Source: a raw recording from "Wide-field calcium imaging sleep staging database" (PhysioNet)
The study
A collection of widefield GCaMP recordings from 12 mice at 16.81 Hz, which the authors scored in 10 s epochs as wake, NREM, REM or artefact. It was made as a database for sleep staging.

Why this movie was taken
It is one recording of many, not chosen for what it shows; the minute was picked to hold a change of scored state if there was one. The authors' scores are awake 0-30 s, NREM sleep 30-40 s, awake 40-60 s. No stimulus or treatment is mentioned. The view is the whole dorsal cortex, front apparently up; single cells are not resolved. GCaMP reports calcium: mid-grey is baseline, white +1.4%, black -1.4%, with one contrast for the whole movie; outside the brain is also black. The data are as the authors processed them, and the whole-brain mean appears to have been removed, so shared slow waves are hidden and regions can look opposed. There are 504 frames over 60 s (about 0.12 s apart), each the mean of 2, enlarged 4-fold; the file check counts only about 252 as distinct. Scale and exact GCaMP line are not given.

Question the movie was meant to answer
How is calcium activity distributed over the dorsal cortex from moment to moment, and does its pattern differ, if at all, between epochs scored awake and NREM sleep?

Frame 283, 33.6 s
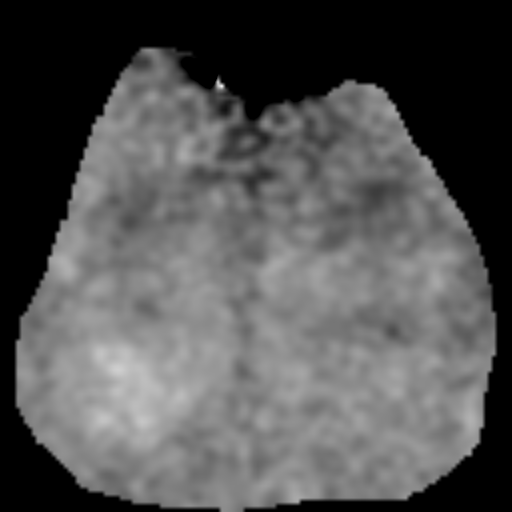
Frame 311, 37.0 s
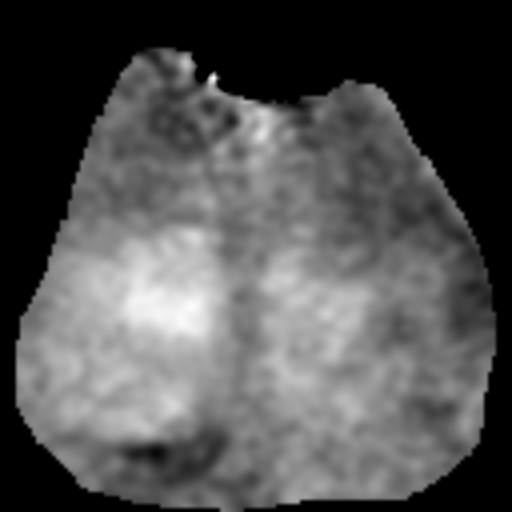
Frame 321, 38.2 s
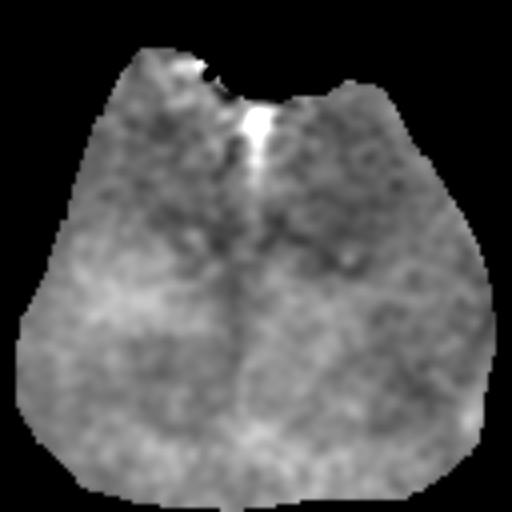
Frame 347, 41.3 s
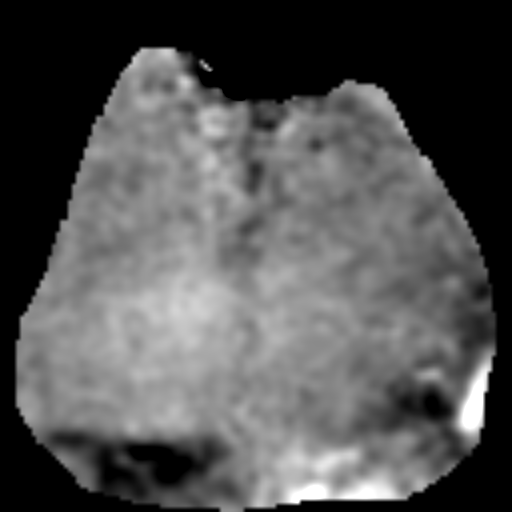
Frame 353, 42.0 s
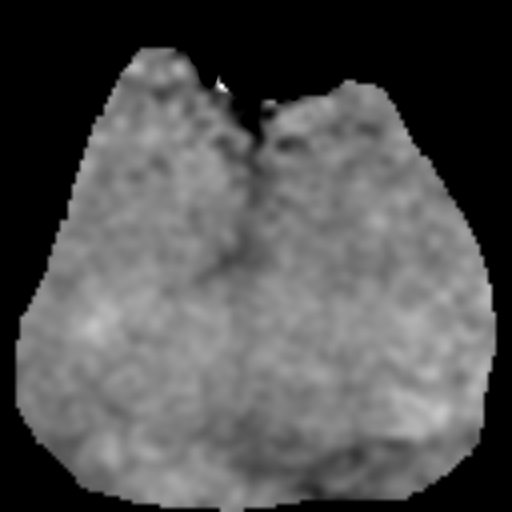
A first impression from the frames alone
Burst train ends with a handover forward that stops at a nearly straight front border. Seen: visual cortex falls to about +0.2% by 36.9 s while medial parietal-hindlimb cortex reaches about +1.2% at 37.0 s. A band then extends laterally and surges again near 37.8 s, but its front edge hardly advances, and anterior sensorimotor cortex stays low. The medial and front edges of the 37.0 s patch are much straighter than those of the earlier round bursts. Inference: activity may pass between areas and stop at an areal or connectivity boundary, or a second generator may start as the first ends. A twitch (dark crescent at 37.0 s) could add to it, and mean removal sharpens the opposition.

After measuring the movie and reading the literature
Sleep bursts switch areas behind a shared border
In one mouse scored asleep, a run of bursts at the back of the cortex gave way once to activity just ahead of it, but the front edge where it seemed to stop was already there during the run, and the same order was not a rule in other recordings.

What remains untested comes first. There is no atlas registration, haemodynamic channel, EEG or video, so the areas, the nature of the edge and any micro-arousal are inferred. A test for a preferred order came out against it: outside this movie the posterior region is followed by the forward band in 3 of 16 episodes, and the reverse happens in 4 of 16 band episodes.

What is seen is one event. During the only epoch scored NREM, the back of the left hemisphere produces a train of bursts whose rhythm (1.3 or 2.4 Hz) is not settled, because detrending changes it and frame averaging could alias a faster one. Between frames 307 and 311 a band further forward brightens, becomes dominant and surges again at 318-319. The posterior region is not yet silent: it rebounds to 0.5% while the band peaks.

The front edge was not made by this handover. The preceding train, centred much further back, already ends in front at the same rows. All four handover windows agree with it in at least three of four column groups; 4.25% of random windows do. The same edge appears in two other recordings of this mouse, though one follows strong movement. It is not always visible: four other events in this movie do not show it. It belongs to moments when posterior cortex is high and anterior cortex low. Other mice were not tested for it. Its fine texture resembles a vessel-like map more than shifted copies usually do, beyond every copy only in the second recording, so a vascular contribution to its shape is plausible.

Movement probably contributes to the surges, both of which lie on rim motion. It is unlikely to be the whole cause: the band rises over frames 307-310 without rim motion, and a similar band in the second recording has none for 3.7 s. Most motion bouts (10 of 14 others) bring no clear rise in the medial band. The lateral part rose two frames before the medial part here, but in two onsets in the second recording they tied once and reversed once.

Processing matters. Removing the mean creates part of the opposition between front and back and may hide shared activity; pixel-weighted regression could sharpen the edge. Pair averaging limits timing to 0.12 s. The minute was chosen to hold a state change.

The nearest paper opened, PMC9653484, already describes visual-retrosplenial and somatosensory patterns as leading modes across sleep and wake; PMC5401891 reports waves in both directions. What is left is one worked example, not a rule. It would take raw channels, landmarks and many scored train endings to go further.

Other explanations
1. Travelling activity passed forward and arrested at an areal boundary: about 12%. For: in the main movie the band follows V, slow correlation peaking at +4 to +8 frames (0.61). Against: the border predates the event, V rebounds while the band peaks, and the order is not preferred elsewhere. The within-train lead of PM over V (r 0.37) is not significant (shift null p = 0.06). 
2. Movement or motion artefact makes the band: about 10% as the whole cause, likely a contributor to the surges. For: both surges lie on rim motion. Against: the rise at 307-310 has no rim motion (at most 1.2 SD), and the fc8 band (378-408) has 0 frames above threshold. Of 14 other motion bouts, PM rises above the 97.5% reference in 3 (one at the movie's start with a one-frame baseline) and equals it in 1; 10 do not. 
3. Vascular or haemodynamic edge: about 18%. For: fine texture matches the vessel-like fc2 map at 0.30 (handover), 0.26 (train) and 0.43 (fc8 band), all above the 97.5% of shifted maps (0.13, 0.21, 0.19). Against: for handover and train some shifted map does as well (maximum 0.31, 0.37); only the fc8 band exceeds all (0.38). Changes within 0.1-0.2 s are too fast for blood volume (established knowledge), but the edge's shape could still be vascular. 
4. Mean removal and display: subtracting a common value cannot make a local edge but does lower anterior cortex and create opposition; pixel-weighted regression could sharpen an edge and cannot be excluded.

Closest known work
PMC9653484 (opened, passages read), nearest: widefield GCaMP6s through sleep and wake; PC1 is visual plus retrosplenial, PC2 somatosensory, organised by anatomy; somatosensory cortex is more active in NREM; facial movement goes with somatosensory and motor activity in wake; REM-like occipital activity is commoner before micro-arousals, the opponent pattern during them. Same: two such territories in sleep. Differs: no burst-by-burst account or border in the passages read. 
PMC5401891 (opened, passages read): voltage imaging from anaesthesia toward awakening; conserved wave motifs, visual-to-motor commoner toward awakening and somatosensory-to-visual less. Same: both orders exist. Differs: waves recruiting at least half the cortex; no train. 
PMC12894671 (opened, passages read): 5-Hz bouts in visual and retrosplenial cortex of awake mice. Differs: frequency (though ours is uncertain) and no somatosensory ending. 
PMC6342525 (abstract only): local NREM rhythms in sensory areas under thalamic reticular control; mechanism not tested here. 
Left as new: one example of a posterior train followed by a forward band behind the same edge; no new principle.

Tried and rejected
Duplicate frames: no adjacent frames identical and no odd/even difference in lag-1 correlation (0.531 versus 0.535). Edge formed by the handover: rejected. Border as a permanent feature, which my first version claimed: withdrawn, absent in 4 of 4 other fc4 events; the quiet-time boundary map in fc4 is also weak. Lateral-first start as a general feature: rejected, 1 of 3 (fc8: tie at 381; medial first, 416 versus 421). PM leading V within the train: not significant (p = 0.06). Preferred V-to-band order: not supported. My first left-hemisphere border rows mixed in the band's rear edge (row 82.5); replaced by the rising-edge search. Single vessel along the whole edge: not demonstrated. Atlas registration: not possible without landmarks or scale.

